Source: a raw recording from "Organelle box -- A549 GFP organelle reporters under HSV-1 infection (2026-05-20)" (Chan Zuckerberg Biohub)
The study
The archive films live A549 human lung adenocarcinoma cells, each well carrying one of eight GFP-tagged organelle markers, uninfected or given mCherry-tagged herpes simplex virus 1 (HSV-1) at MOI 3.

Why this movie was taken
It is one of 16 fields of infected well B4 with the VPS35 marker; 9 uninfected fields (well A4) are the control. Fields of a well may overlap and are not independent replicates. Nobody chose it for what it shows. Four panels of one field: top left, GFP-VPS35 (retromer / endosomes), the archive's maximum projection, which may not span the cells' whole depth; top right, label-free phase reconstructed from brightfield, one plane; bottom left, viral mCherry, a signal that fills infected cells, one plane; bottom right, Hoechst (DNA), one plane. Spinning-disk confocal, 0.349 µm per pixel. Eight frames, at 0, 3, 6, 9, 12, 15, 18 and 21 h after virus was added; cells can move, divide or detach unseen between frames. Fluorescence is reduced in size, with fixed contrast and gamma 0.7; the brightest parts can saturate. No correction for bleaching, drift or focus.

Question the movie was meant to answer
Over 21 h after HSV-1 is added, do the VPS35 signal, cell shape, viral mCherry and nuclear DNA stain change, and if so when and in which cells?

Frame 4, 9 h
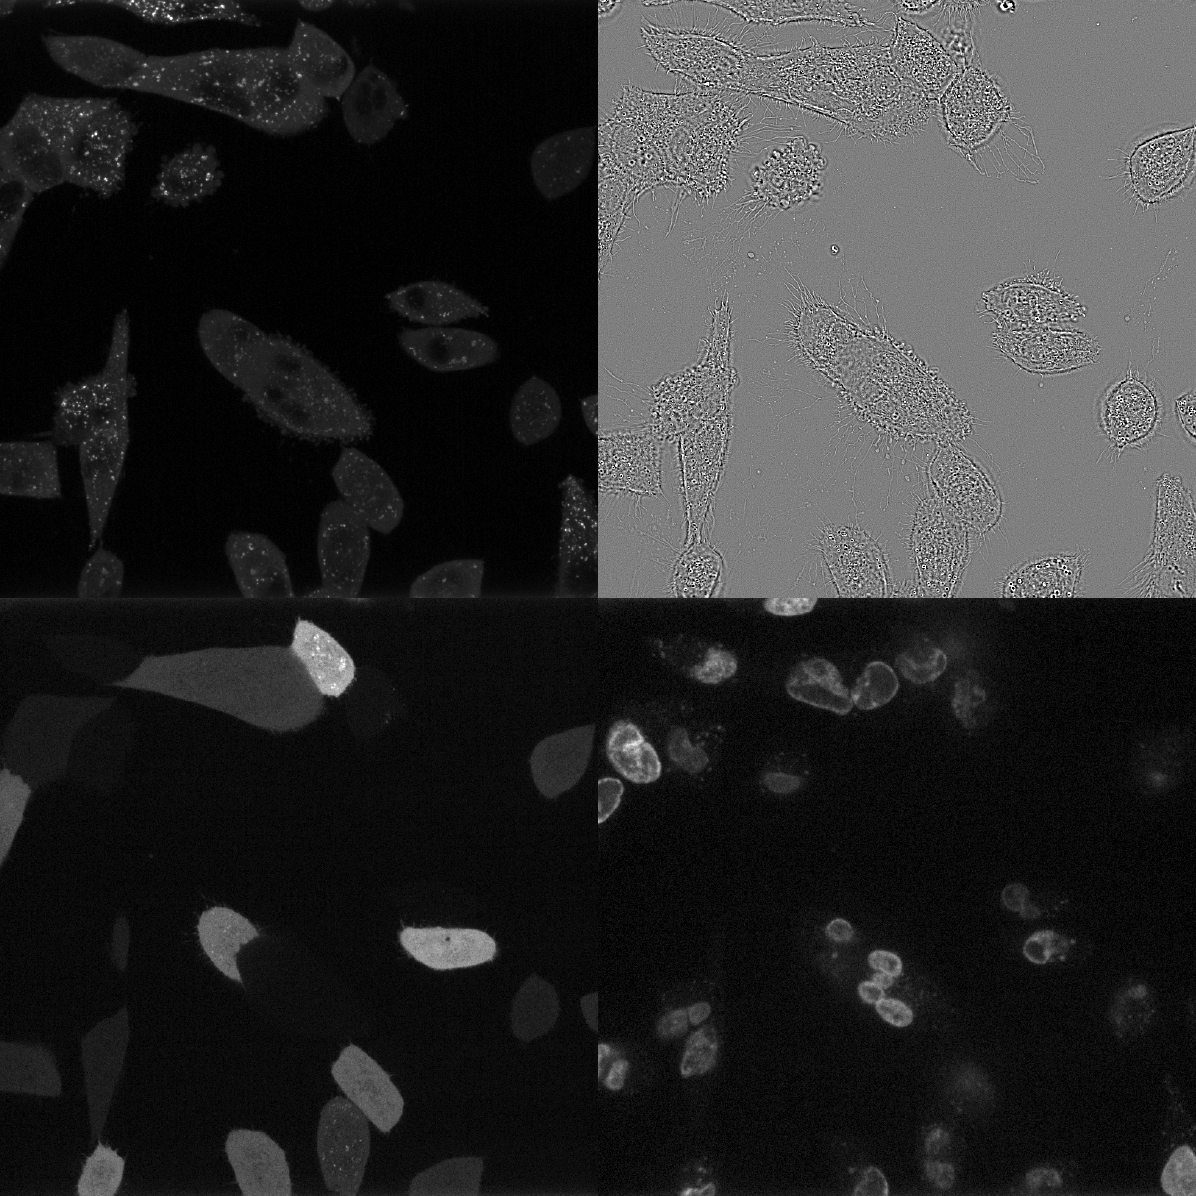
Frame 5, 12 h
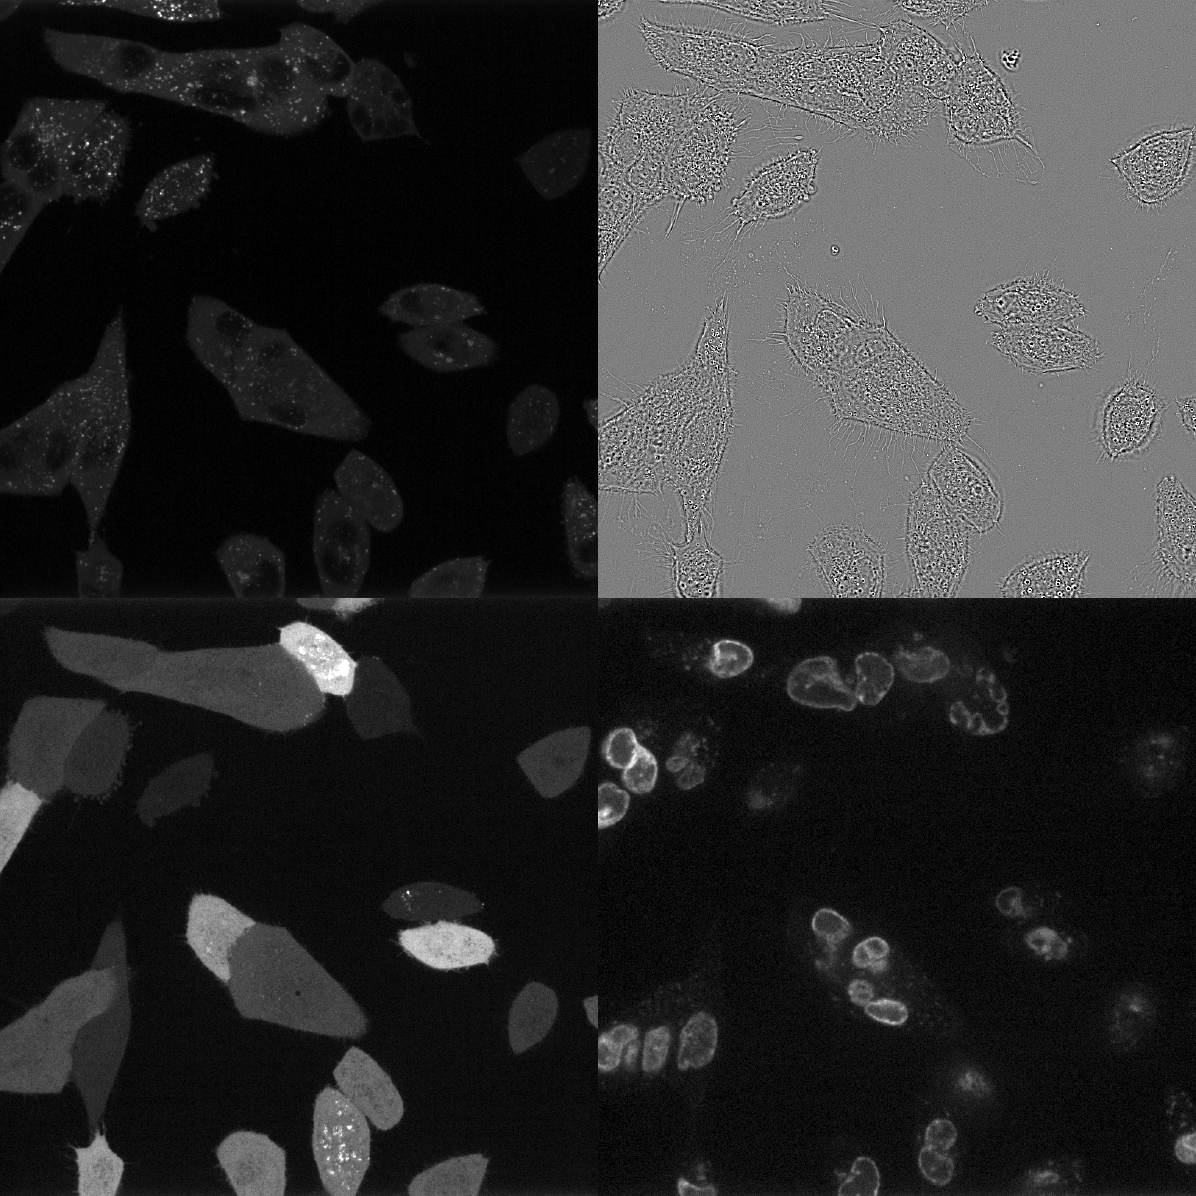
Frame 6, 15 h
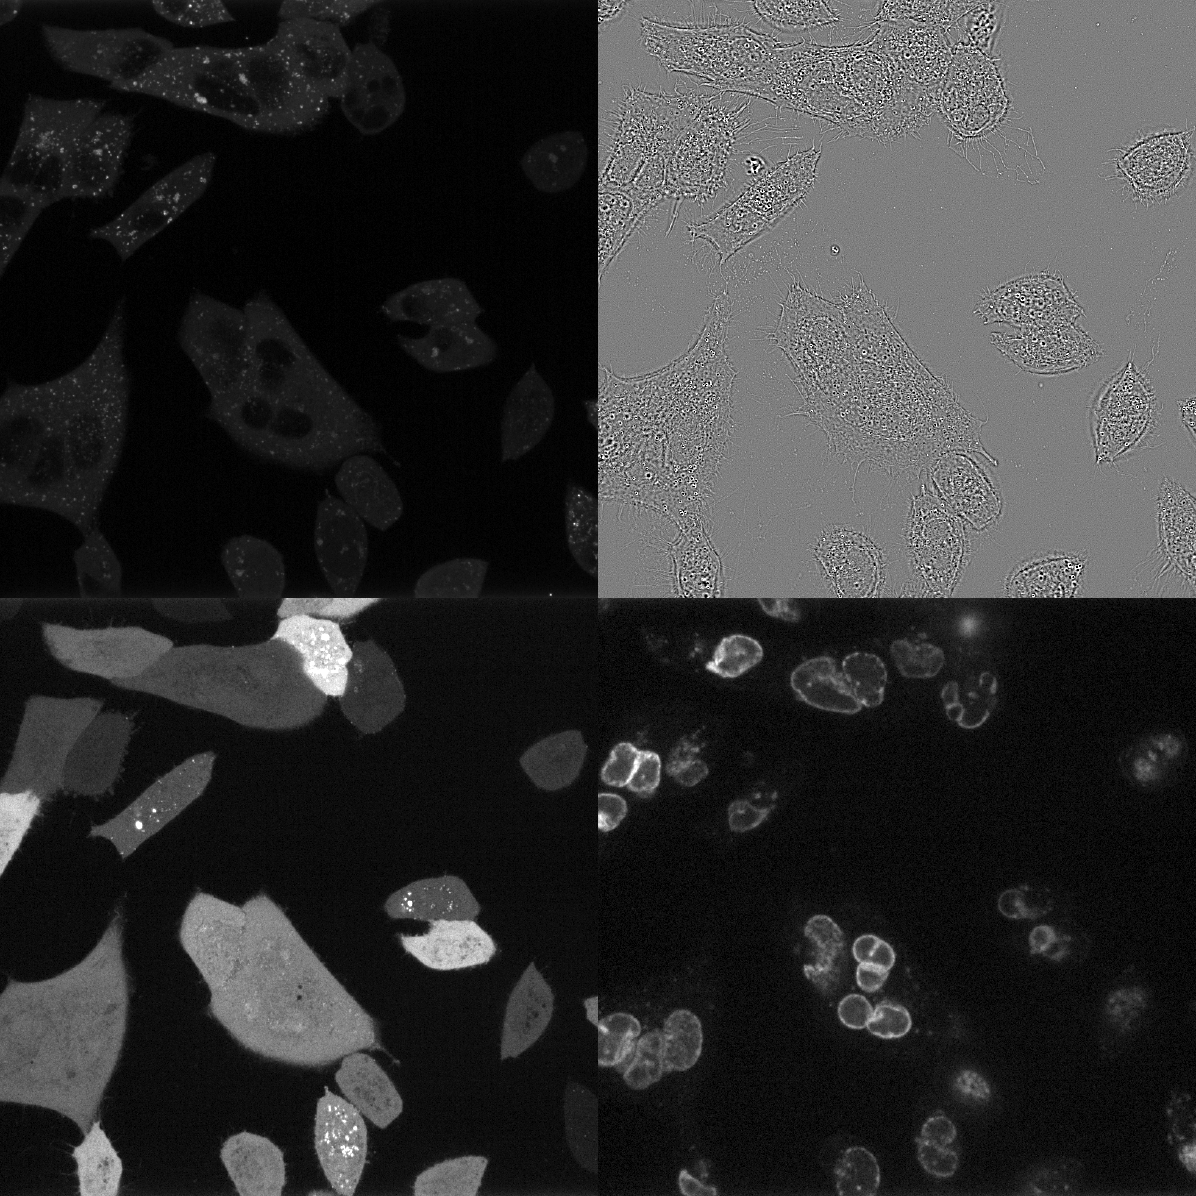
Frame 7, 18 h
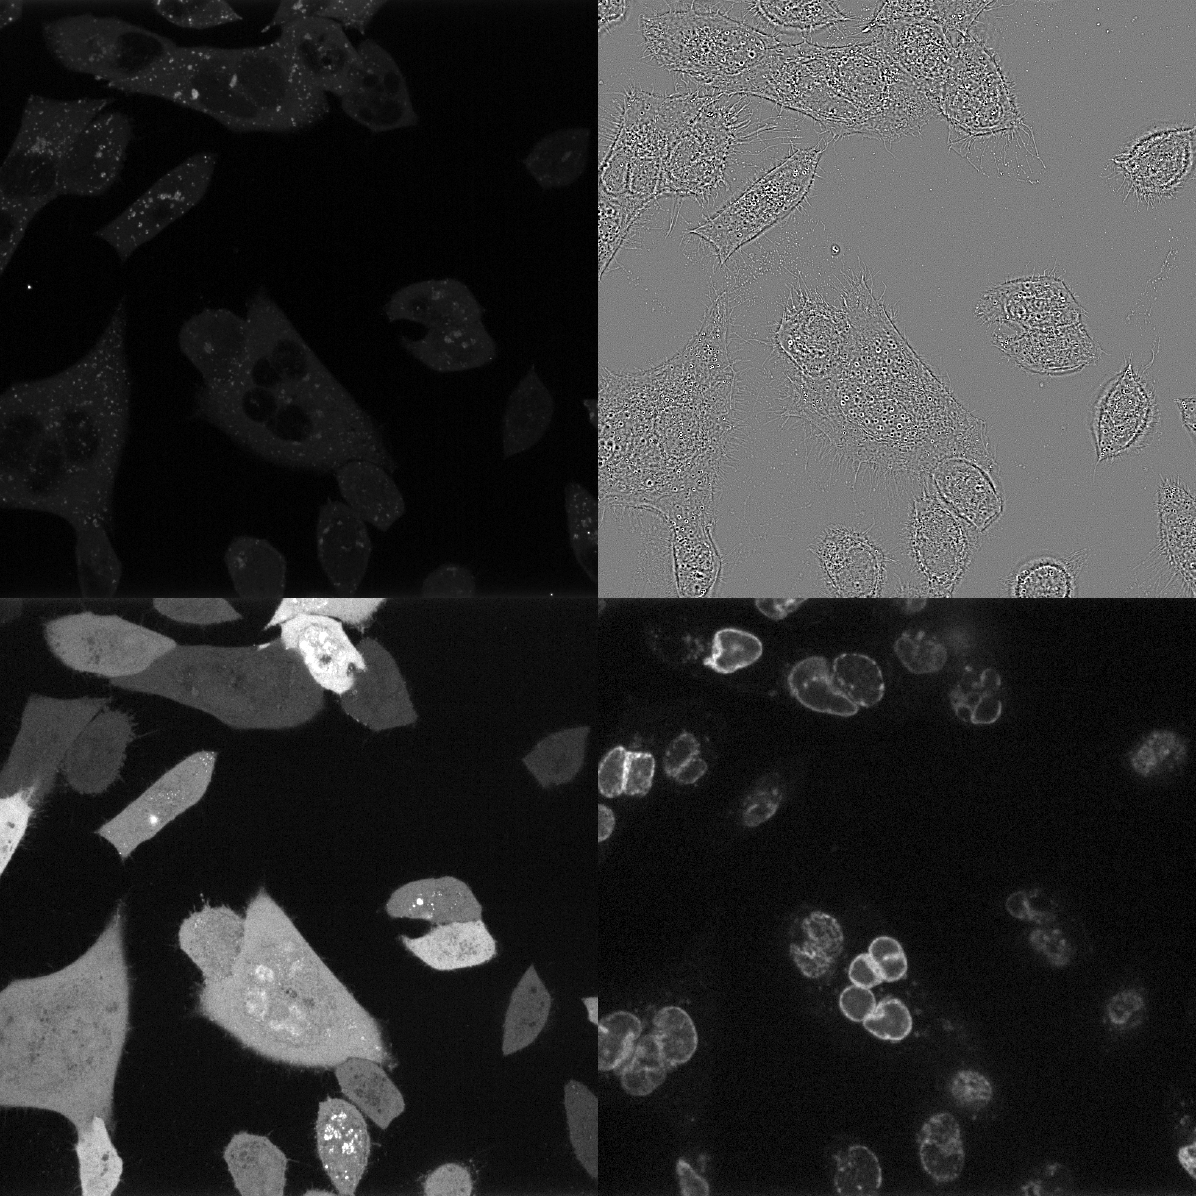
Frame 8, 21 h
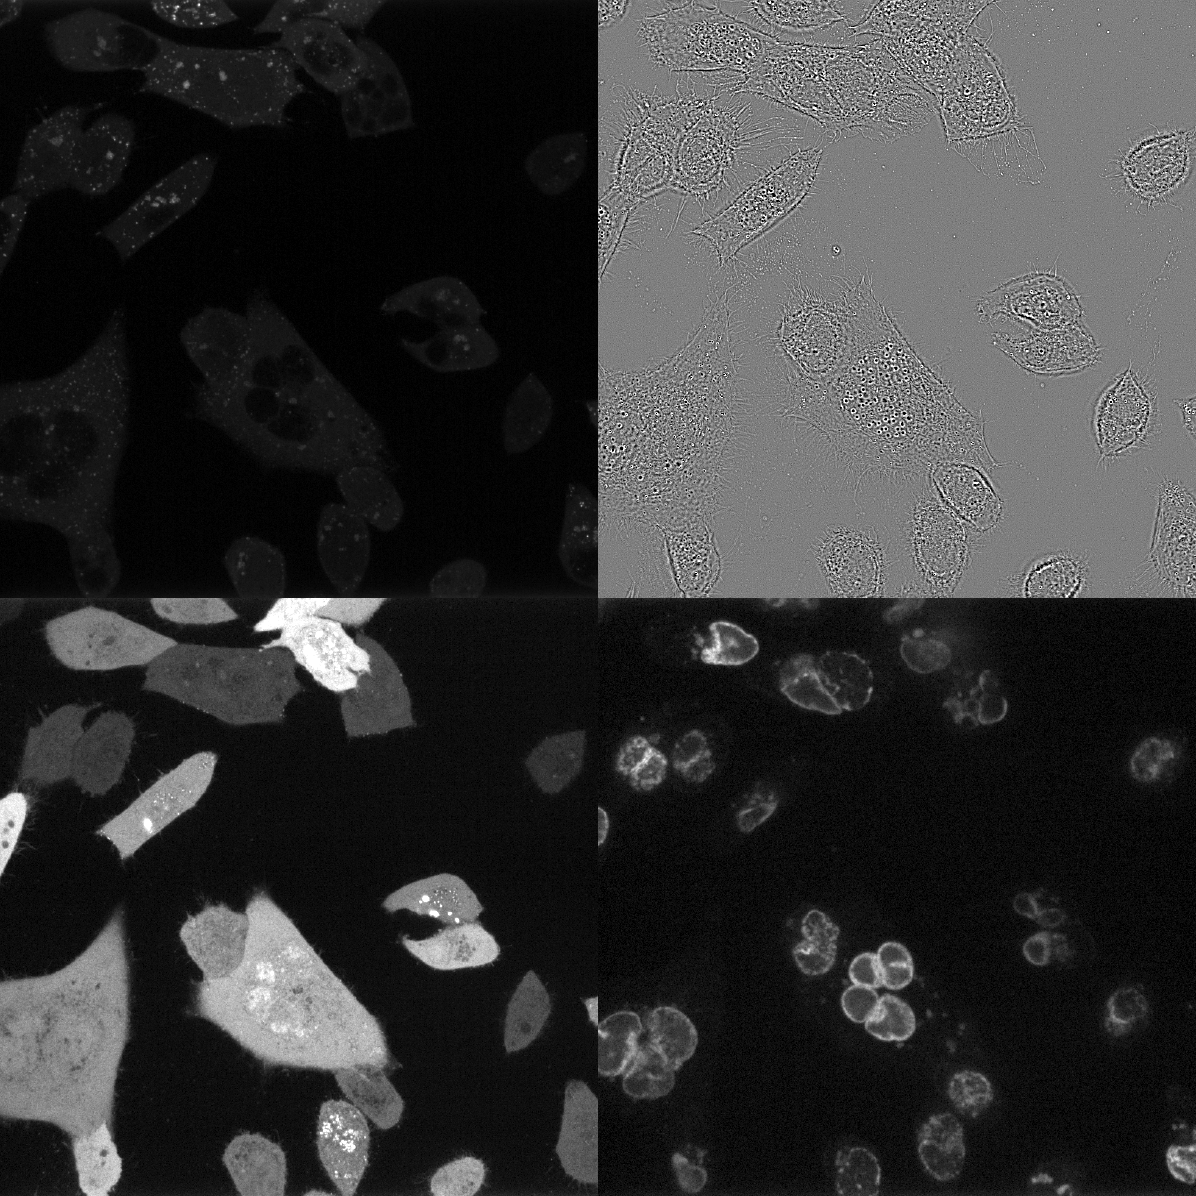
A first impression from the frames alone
Clustered nuclei in one cytoplasm convert together after a late start, and the cell overtakes an earlier neighbour. The multinucleate cell is barely above background at 9 h while its neighbour is clearly bright, yet it becomes clearly positive at 12 h and is brighter than the neighbour by 18 h. Its nuclei round up and gain similar Hoechst rims at nearly the same time. In a shared cytoplasm, viral regulators made from one nucleus could activate genomes in the others (inference), giving a delayed but synchronous, steep rise. Alternatives are simultaneous infection of every nucleus, or slow dilution in a large cell. The cell was multinucleate at 0 h, so it is a natural test of cytoplasmic coupling that does not depend on virus-induced fusion.

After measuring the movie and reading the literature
Four-nucleus cell infects late but not unusually
A cell that already had about four nuclei lit up with virus a few hours after its neighbour and then became brighter, but 7 of the 9 other late-starting cells measured in the same well also passed at least one earlier cell, so the movie gives no sign that sharing a cytoplasm changes the infection, although it cannot rule it out.

The mechanism proposed, viral regulators shared between nuclei, cannot be tested in this movie. What is seen is one cell.

That cell held about four nuclei in a single VPS35-GFP outline before any viral signal appeared, so its multinucleation was not caused by the virus. Its compact neighbour, whose nucleus is strongly lobed, was mCherry-positive by 6 h. The multinucleate cell was negative at 6 h and only just positive at 9 h; that weak signal is genuine, 0.005-0.006 far from the neighbour against 0.0006 in empty areas. It then rose to 0.12, 0.36, 0.50 and 0.56 while the neighbour levelled off near 0.44, crossing between 15 and 18 h. The first reader described this correctly.

Its nuclei also change close together at 3 h resolution: three of four measured have Hoechst rims at 12 h and all at 15 h. Rims are the known result of growing HSV-1 replication compartments. The rim measure is inflated where nuclei touch, already 1.45-1.85 at 0 h, and the one plain nucleus at 12 h may be lagging or out of plane.

Do the late start, steep rise and overtaking need several nuclei? In 39 hand-tracked cells from four fields of one well, ten were still at or below 0.0105 at 9 h, and eight of the ten passed at least one earlier cell of their field by 18 h. Three of these, f, g and P4, have one main nucleus. P4's integrated signal nearly retraces the four-nucleus cell's: 1043, 4213, 6148, 8290 against 1107, 4095, 7079, 8439. The four-nucleus cell's steepest rise ranks sixth of 39. A multilobed cell, l, rose to only 0.12.

Some results point the other way. The four-nucleus cell did outpace seven of ten early cells in its field, and the steepest late cell, e, is multilobed. P4's nucleus is large, folded and has an attached lobe, so it may hold extra genomes; e and l looked like single lobed masses at 0 h, so they are uncertain examples of multinucleation. In e one nuclear group seems to convert before the other, but the measurement did not confirm it.

The reporter is also unsuited: mCherry is nearly equal in nuclei and cytoplasm, so it cannot say which nucleus expressed first. Single-plane imaging could create or hide apparent synchrony, but not readily the crossing.

Published single-cell work already reports HSV-1 onset spread above 3 h and variable slopes. I found no paper timing sister nuclei in pre-existing multinucleate cells; that question stays open. Conclusion: a real but ordinary sequence, with coupling neither shown nor excluded.

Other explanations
1) Cytoplasmic coupling (regulators from one nucleus start genomes in its sisters): not excluded, not tested. For: near-together rims in 1 cell, and e steep. Against it as a needed cause: f, g and P4 rise late and overtake with one main nucleus; l is slow. About 10% as a material contribution.
2) Independent near-simultaneous infection of all nuclei: equally compatible at MOI 3 (inference); not separable from 1 at 3 h steps.
3) Dilution in a large cell: footprint about twice the neighbour's at 9 h (5913 px GFP vs 2995 px mCherry mask), but concentration differs 47-fold; small part at most, height unknown. Per area-integrated signal the large cell makes more virus reporter than small ones (f reaches 3846 at 21 h), so size may well matter to the total.
4) Spill-over at 9 h: only near the border.
5) Fusion or reporter transfer from the neighbour: a sharp boundary persists and levels diverge to 21 h; unlikely.
6) Sister asynchrony: in e the left lobe group looks rimmed and more speckled first at 12 h; one plane, and the metric did not confirm it (1.39, 2.07 left vs 1.30 right at 12 h; 1.32 vs 1.28 at 15 h).

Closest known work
Nearest opened: PMC5671993 (passages read): live mCherry HSV-1, MOI 5, Vero; onset differs by more than 3 h between cells; earlier onset correlates with higher expression though not always; variability attributed mostly to events in the nucleus. Same: reporter type, onset spread. Differs: Vero cells, finer time steps; no multinucleate analysis in the passages read.
PMC5676043 (passages read): CFP HSV-1 single-cell curves; lag 5 +/- 1.7 h, slope CV 0.74. Same: variable lag and slope. Differs: cell line; no multinucleate passage returned.
PMC6832731 (passages read); PMC5473834 (abstract only): chromatin moves to the nuclear edge as replication compartments grow. Same: Hoechst rims. Differs: no sister-nucleus comparison in what was read.
PMC5138200 (passages read): a limited number of HSV genomes start expression per cell.
Left as new: only the untested question of timing among sister nuclei of cells multinucleate before infection; no direct match in checks.

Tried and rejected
First background discs fell on a cell; discarded for a low-percentile background.
Flood-fill areas for P4 and g merged neighbours; P4 redone by hand, g's not used.
The automatic rim distribution had too few isolated nuclei and touching-wall artefacts; no synchrony statistic is claimed.
Corrected on review: I first wrote that field 0 showed no overtaking; the count shows a weak case (H passed 2 of 9). I also first called the interpretation 'not supported'; 'cannot tell' is fairer for the coupling mechanism.
Processing: mCherry and Hoechst are single planes, so focus or cell height could change levels and rims; GFP projection was used only for outlines; gamma was undone, saturation and seams checked. These cannot readily make the crossing, which holds over two frames and in one panel, but could make or hide the apparent synchrony.
Not done: 3D volumes, finer timing, the other 12 infected fields. Cells were chosen and tracked by hand, not blind.

